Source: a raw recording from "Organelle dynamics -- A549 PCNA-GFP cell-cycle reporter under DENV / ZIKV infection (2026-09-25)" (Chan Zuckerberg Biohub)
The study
Live A549 human lung adenocarcinoma cells, endogenously tagged with PCNA-GFP (a reporter of S-phase DNA replication foci), were left uninfected or infected with dengue or Zika virus at MOI 5 and imaged in 3D on a combined label-free and light-sheet microscope. Seeding was 70,000 cells per well.

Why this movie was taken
It is one of 33 fields of the Zika condition (well C4), part of a collection comparing organelle and cell-cycle dynamics across the three conditions. It was not chosen for what it shows and may be uneventful. Left: PCNA fluorescence (white), a projection that may not span the full cell depth, gamma 0.55; the brightest parts can saturate. Right: label-free phase of the same field, one plane. 91 frames, 30 min apart, 3 to 48 h after infection; 0.227 µm per pixel. Virus was added before filming began. No channel reports which cells are infected, and bleaching, drift and focus are uncorrected. Fields of one well can overlap, so they are not independent replicates.

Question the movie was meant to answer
No specific question is stated. Neutrally: how do the PCNA signal, and the shape, number and behaviour of the cells, change or stay the same over this period in a Zika-exposed well?

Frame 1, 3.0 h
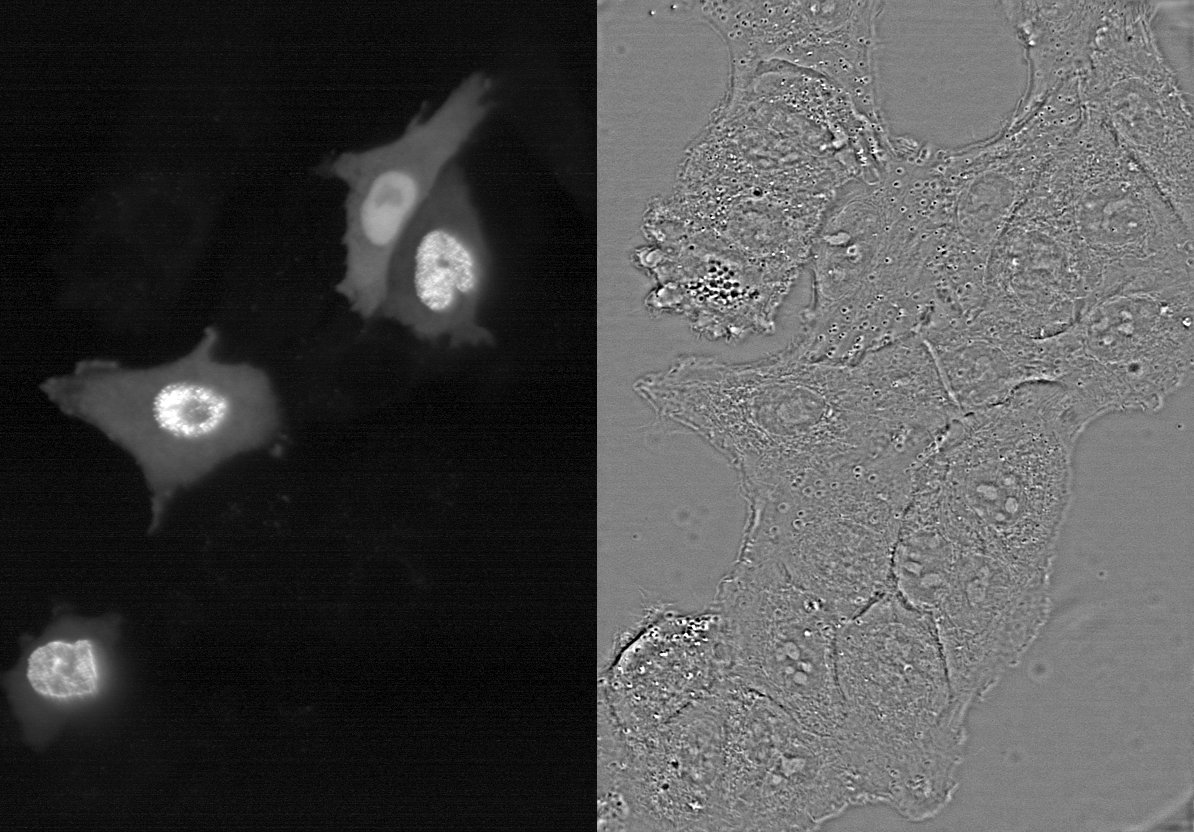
These A549 cells form a loosely joined epithelial island, spread flat with open substrate at its margins. PCNA is the ring-shaped clamp that holds DNA polymerases on their template. Outside S phase it is spread through the nucleus, and during replication it gathers into foci whose pattern shifts from many fine spots early, to the nuclear and nucleolar rims, to a few large spots late. Only four cells carry a clear PCNA signal, although phase shows well over a dozen, so most probably lack the tagged allele or express little of it; their cell-cycle stage cannot be read.

Three of the four are replicating DNA. Two nuclei, one in the upper pair and one in the cell at the island's left edge, are packed with small foci, suggesting early to mid S phase. The lower-left nucleus has signal concentrated along its rim and internal patches, perhaps mid S. The fourth is smooth, with PCNA excluded from a nucleolus, which fits G1 or G2.

Zika replicates its RNA on ER membranes in the cytoplasm, and in other work it can disturb the cell cycle and cause vacuolation or death. At 3 h, entry and first translation are probably under way, but nothing here identifies infected cells. The granular, vesicle-rich cells at upper left could be stressed for other reasons.

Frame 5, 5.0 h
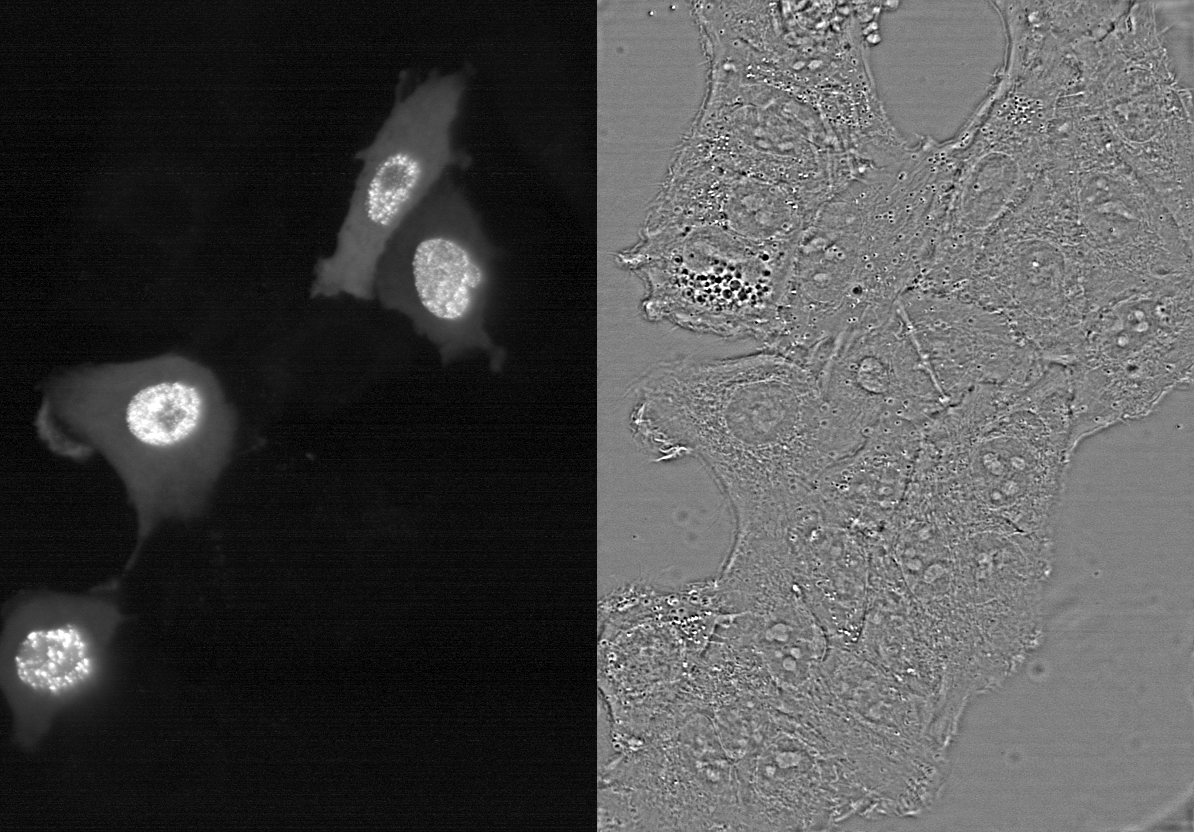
The cycle keeps advancing at this early stage of exposure. The previously smooth nucleus in the upper pair stays diffuse through 4.5 h, then fills with bright foci by 5.0 h as PCNA is loaded onto replicating DNA; this favours G1, rather than G2, for its earlier state, with S-phase entry within the last half hour. The lower-left nucleus moves gradually from rim and patch labelling to discrete, coarser foci, consistent with replication shifting toward later-replicating chromatin. The other two nuclei remain in S phase.

In the central island, two cells lacking clear PCNA signal round up at 3.5 h, leaving retraction fibres on the substrate, and respread by 4.0 h. More small cell outlines and nuclei there suggest division, although chromosome separation was not resolved.

The vesicle-rich upper-left cell now holds larger dark bodies, perhaps vacuoles or lipid droplets; Zika is one possible cause, not a demonstrated one. The left-edge cell pushes out a curled ruffle and lengthens a thin process toward its lower neighbour.

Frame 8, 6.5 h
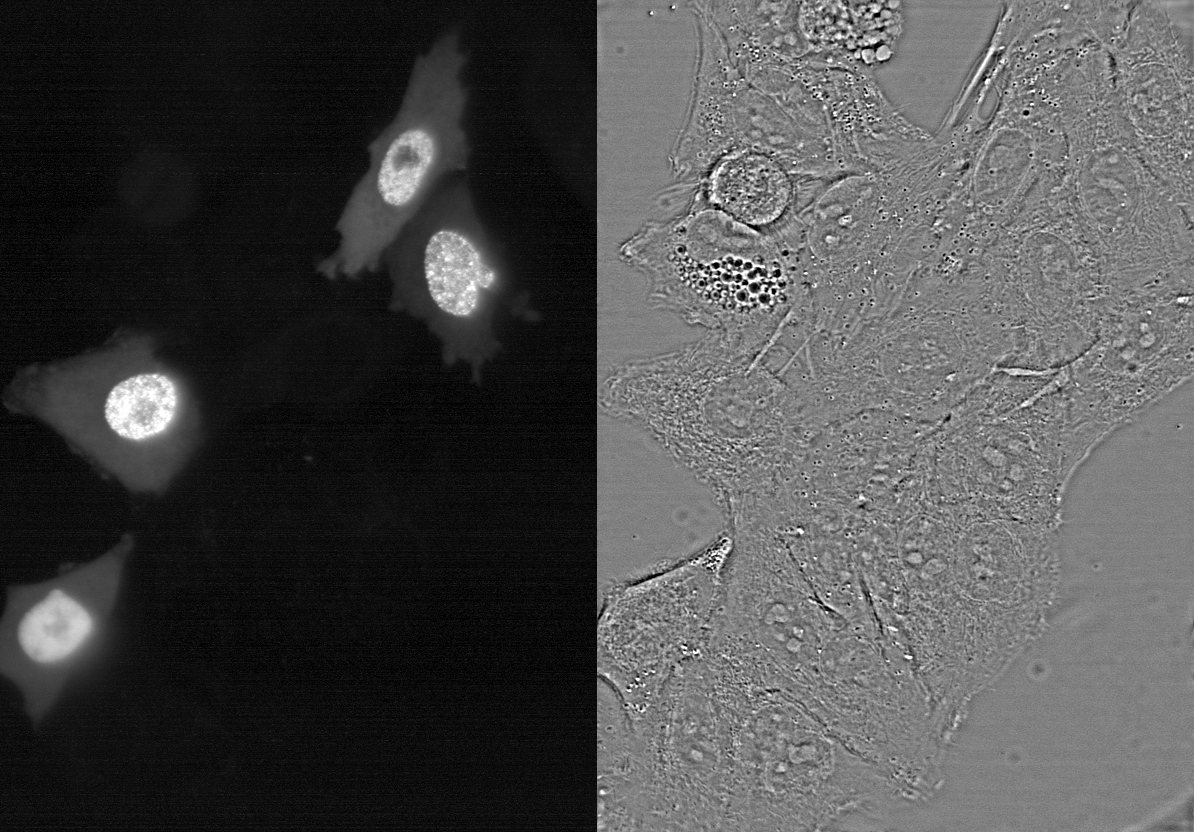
The lower-left cell finishes replicating its DNA and enters G2. Its coarse foci at 5.0 h are almost gone by 5.5 h, and PCNA stays smooth apart from the nucleolus through 6.5 h. This is the expected result of clamps being unloaded once the last replicons finish, known from other work to depend on ATAD5; it supports the earlier late-S reading. The other three labelled nuclei keep their foci, so S phase continues in them, and the recent entrant in the upper pair now has more densely packed foci.

Above the vesicle-rich cell, a neighbour that was flat at 6.0 h is a smooth sphere by 6.5 h, with a very faint PCNA-channel disc. Mitotic rounding is likely, since no blebs are visible, but chromosomes are unresolved and death remains possible. The vesicle-rich cell's dark bodies have become more numerous and slightly larger, capping one side of its nucleus, so the cell is accumulating them. The blebbed cell at the top edge looks rounder and may be dying. Neither change can be attributed to Zika.

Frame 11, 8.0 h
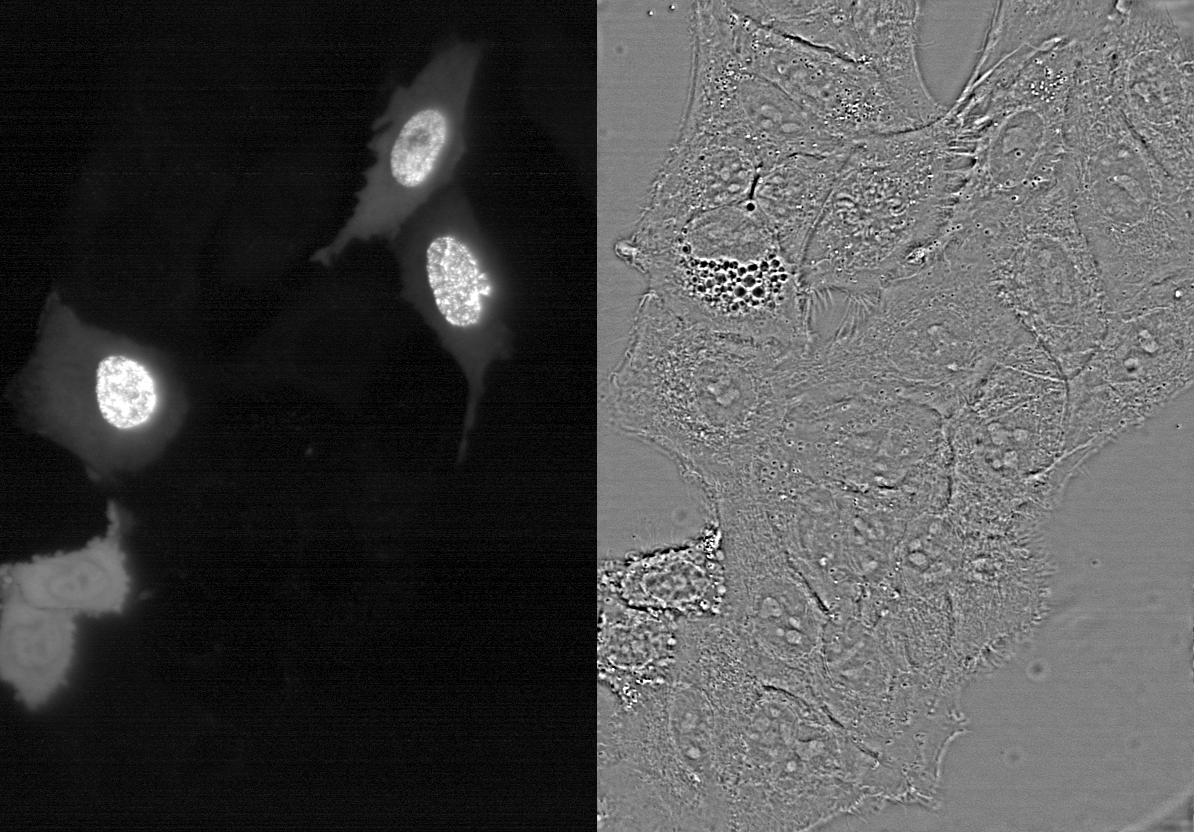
The lower-left cell divides. By 7.0 h it is a smooth sphere with PCNA evenly spread through it, as expected once the nuclear envelope breaks down and unbound PCNA mixes with cytoplasm. By 7.5 h there are two daughters, and by 8.0 h they are spreading with ruffled edges. Their nuclear outlines are visible, but PCNA is hardly enriched inside, so nuclear import has probably not yet restored its G1 level. Only about 1.5 h separates the loss of obvious foci from rounding, a short G2 unless faint late foci went undetected.

The rounded cell above the vesicle-rich one also divided: two nuclei now flank a new dark boundary, supporting mitosis over death. The blebbed top-edge cell appears to have flattened by 7.5 h, which weakens my suggestion that it was dying.

The other three labelled nuclei remain in S phase; foci in the left-edge cell and the lower of the upper pair look coarser, consistent with mid S. These completed divisions show that Zika exposure has not broadly blocked mitosis by 8 h, though the dividing cells may be uninfected.

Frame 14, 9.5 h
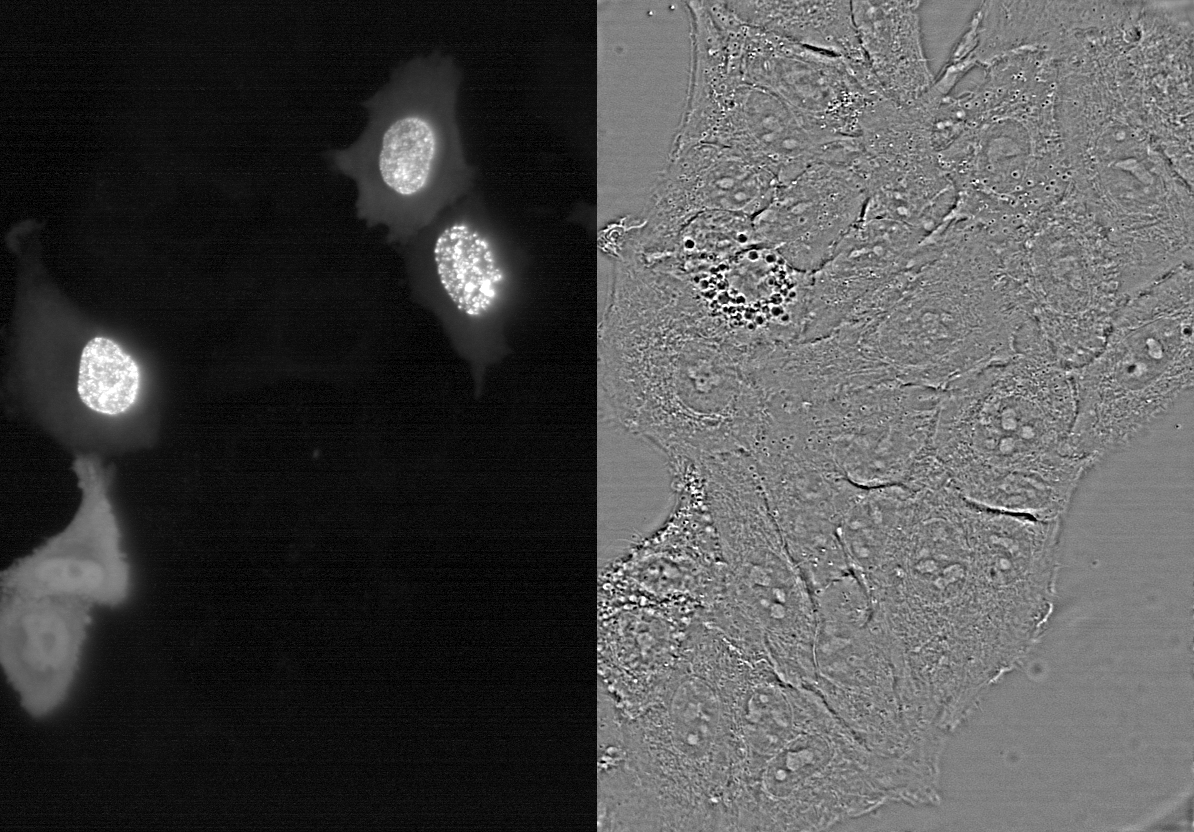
Replication programs continue to diverge. In the lower cell of the upper pair, S phase moves to later-replicating chromatin: PCNA collects into fewer, coarser foci with darker nucleoplasm between them, consistent with mid-to-late S. Its clustered signal persists at an irregular bulge of the nuclear edge. The upper cell retains finer foci after entering S near 5.0 h, while the left-edge nucleus stays densely labelled. The lower-left daughters keep spreading; modest nuclear PCNA enrichment suggests import is recovering, with no replication foci evident.

The vesicle-rich cell probably divides, and shares its cargo unequally. Its nucleus loses visible nucleoli by 8.0 to 8.5 h, and at 9.0 h a compact, blebbed body holding most of the dark bodies lies against a smaller blebbed patch holding a few. By 9.5 h two nuclei lie on either side of a new dark boundary: one is ringed by dark bodies, the other has only a handful. Chromosomes were not resolved, so division is an inference, but the cell plainly did not die. Its right-hand neighbour contracts into a two-lobed form at 8.5 h, with a clumped centre in each lobe and retraction fibres, and respreads by 9.0 h, which also fits division. Neither episode identifies Zika infection.

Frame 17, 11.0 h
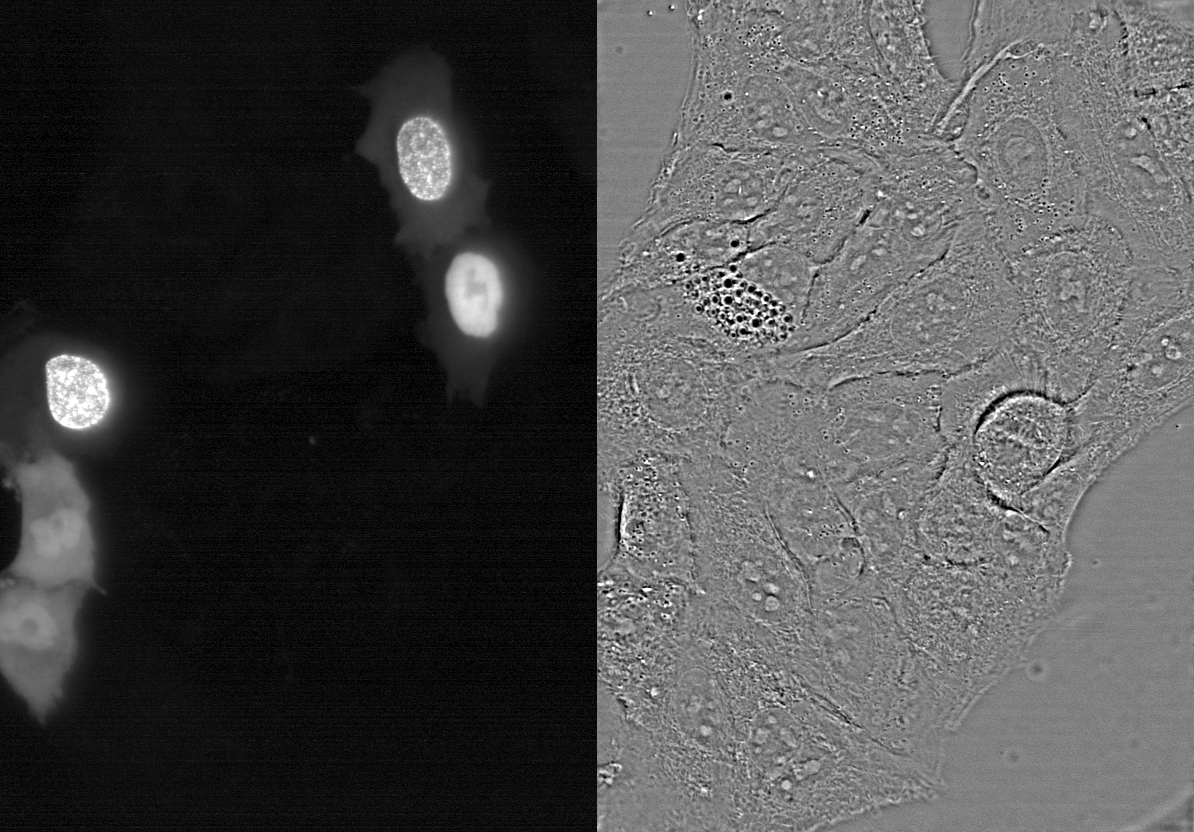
The lower cell of the upper pair completes S phase. Its PCNA gathers into larger, sparser foci through 10.5 h, then becomes smooth outside the nucleolus by 11.0 h, indicating clamp release and entry into G2. This supports the earlier mid-to-late S reading and places at least 7.5 h of its S phase within the movie. Its upper partner still has fine foci, while the left-edge nucleus shows stronger rim and patch labelling, consistent with mid S. The lower-left daughters have modest nuclear enrichment without foci, as expected in G1.

Mitosis also continues among unlabelled cells. In the lower island, one cell rounds at its edges by 10.0 h, forms two lobes by 10.5 h and flattens by 11.0 h, probably having divided. Its nucleolus-rich neighbour is now spherical, its nucleoli gone and a band across it, probably a metaphase plate.

The vesicle-rich cell's dark bodies collapse from a ring into one compact cluster, perhaps displaced beside the nucleus; nothing ties this to Zika.

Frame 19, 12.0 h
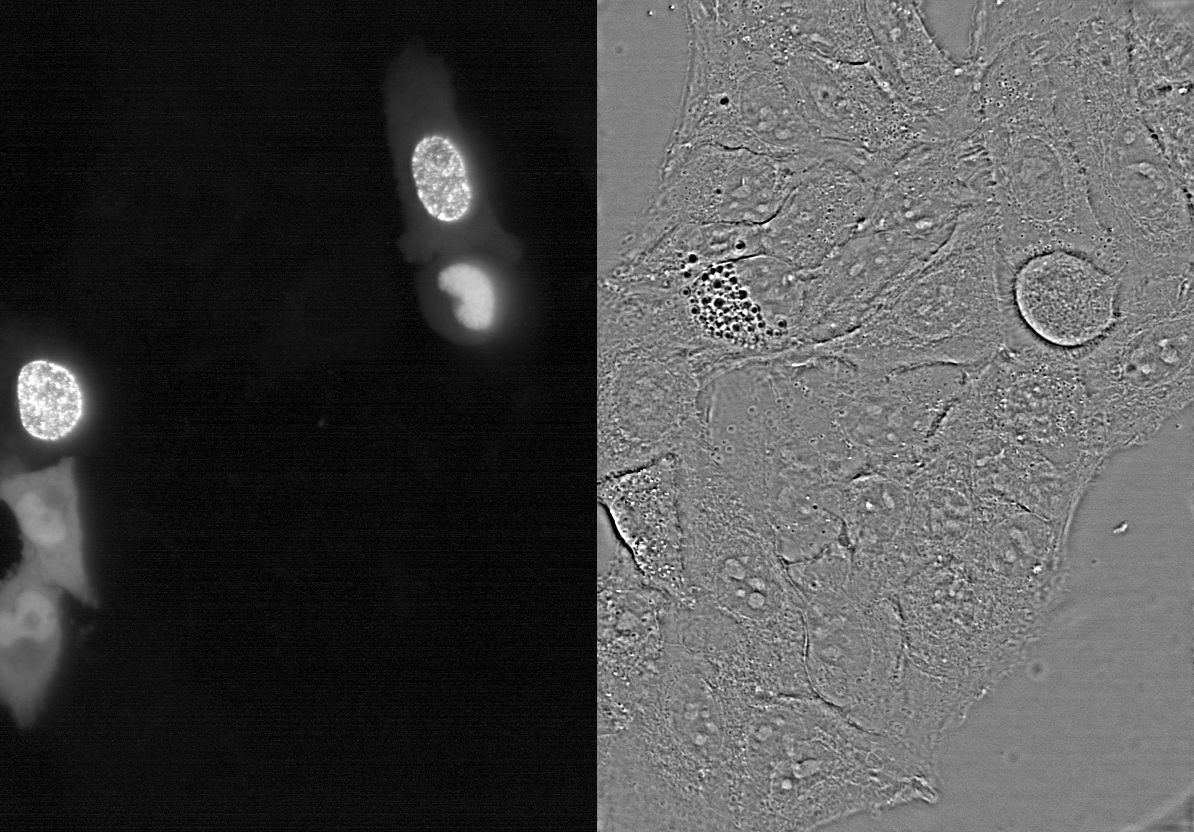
The lower cell of the upper pair is entering mitosis. It draws in its margins by 11.5 h and is a smooth sphere by 12.0 h, yet its diffuse PCNA remains inside a now deeply notched nucleus. Rounding has therefore preceded full mixing with the cytoplasm, which suggests prophase with the envelope not yet open. In other cells, dynein pulling near the centrosomes indents the envelope just before breakdown; that could explain the notch. Foci disappeared only 1 to 1.5 h earlier, so this is the second apparently short G2, again unless faint late foci were missed.

Its upper partner, 7 h after S-phase entry, shifts PCNA toward the nuclear rim and coarser internal patches, consistent with mid S. The left-edge nucleus keeps its mid-S pattern, and the lower-left daughters remain focus-free.

The unlabelled metaphase-like cell is no longer round by 11.5 h; flattened cells with nuclei occupy its place, so it probably divided. The dark bodies stay clustered beside a clear nucleus, supporting a juxtanuclear position.

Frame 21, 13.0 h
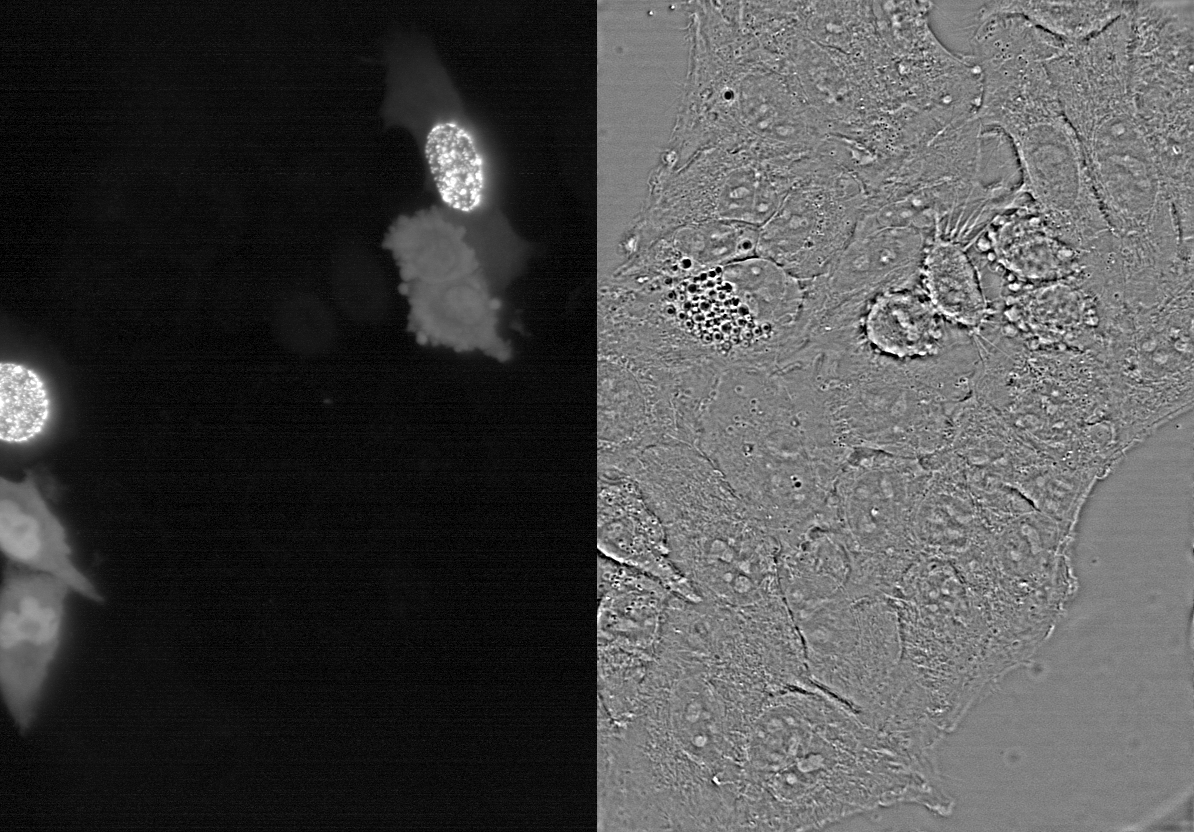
The lower cell of the upper pair completes division, supporting the prophase reading. By 12.5 h its PCNA has spread from the notched nucleus through a blebbed, two-lobed body, as expected after envelope breakdown. By 13.0 h two daughters are separating, with faint nuclear outlines but little nuclear PCNA. Breakdown, chromosome segregation and most of furrowing therefore fit into about 30 min. Their blebs probably reflect cortical contractility and pressure release during cytokinesis; paired, nucleated daughters argue against apoptosis.

Beside them, an area that was flat at 12.5 h now holds two compact, blebbed cells with retraction fibres and very faint PCNA-channel discs. They are probably daughters of a fast mitosis, though contraction of two neighbours is possible because no metaphase was caught.

The upper partner, 8 h after S-phase entry, now gathers PCNA into coarser, separated foci, consistent with mid-to-late S. The left-edge nucleus keeps its rim-and-patch pattern, and the lower-left daughters remain focus-free. Division thus continues at 13 h, without showing whether these cells are infected.

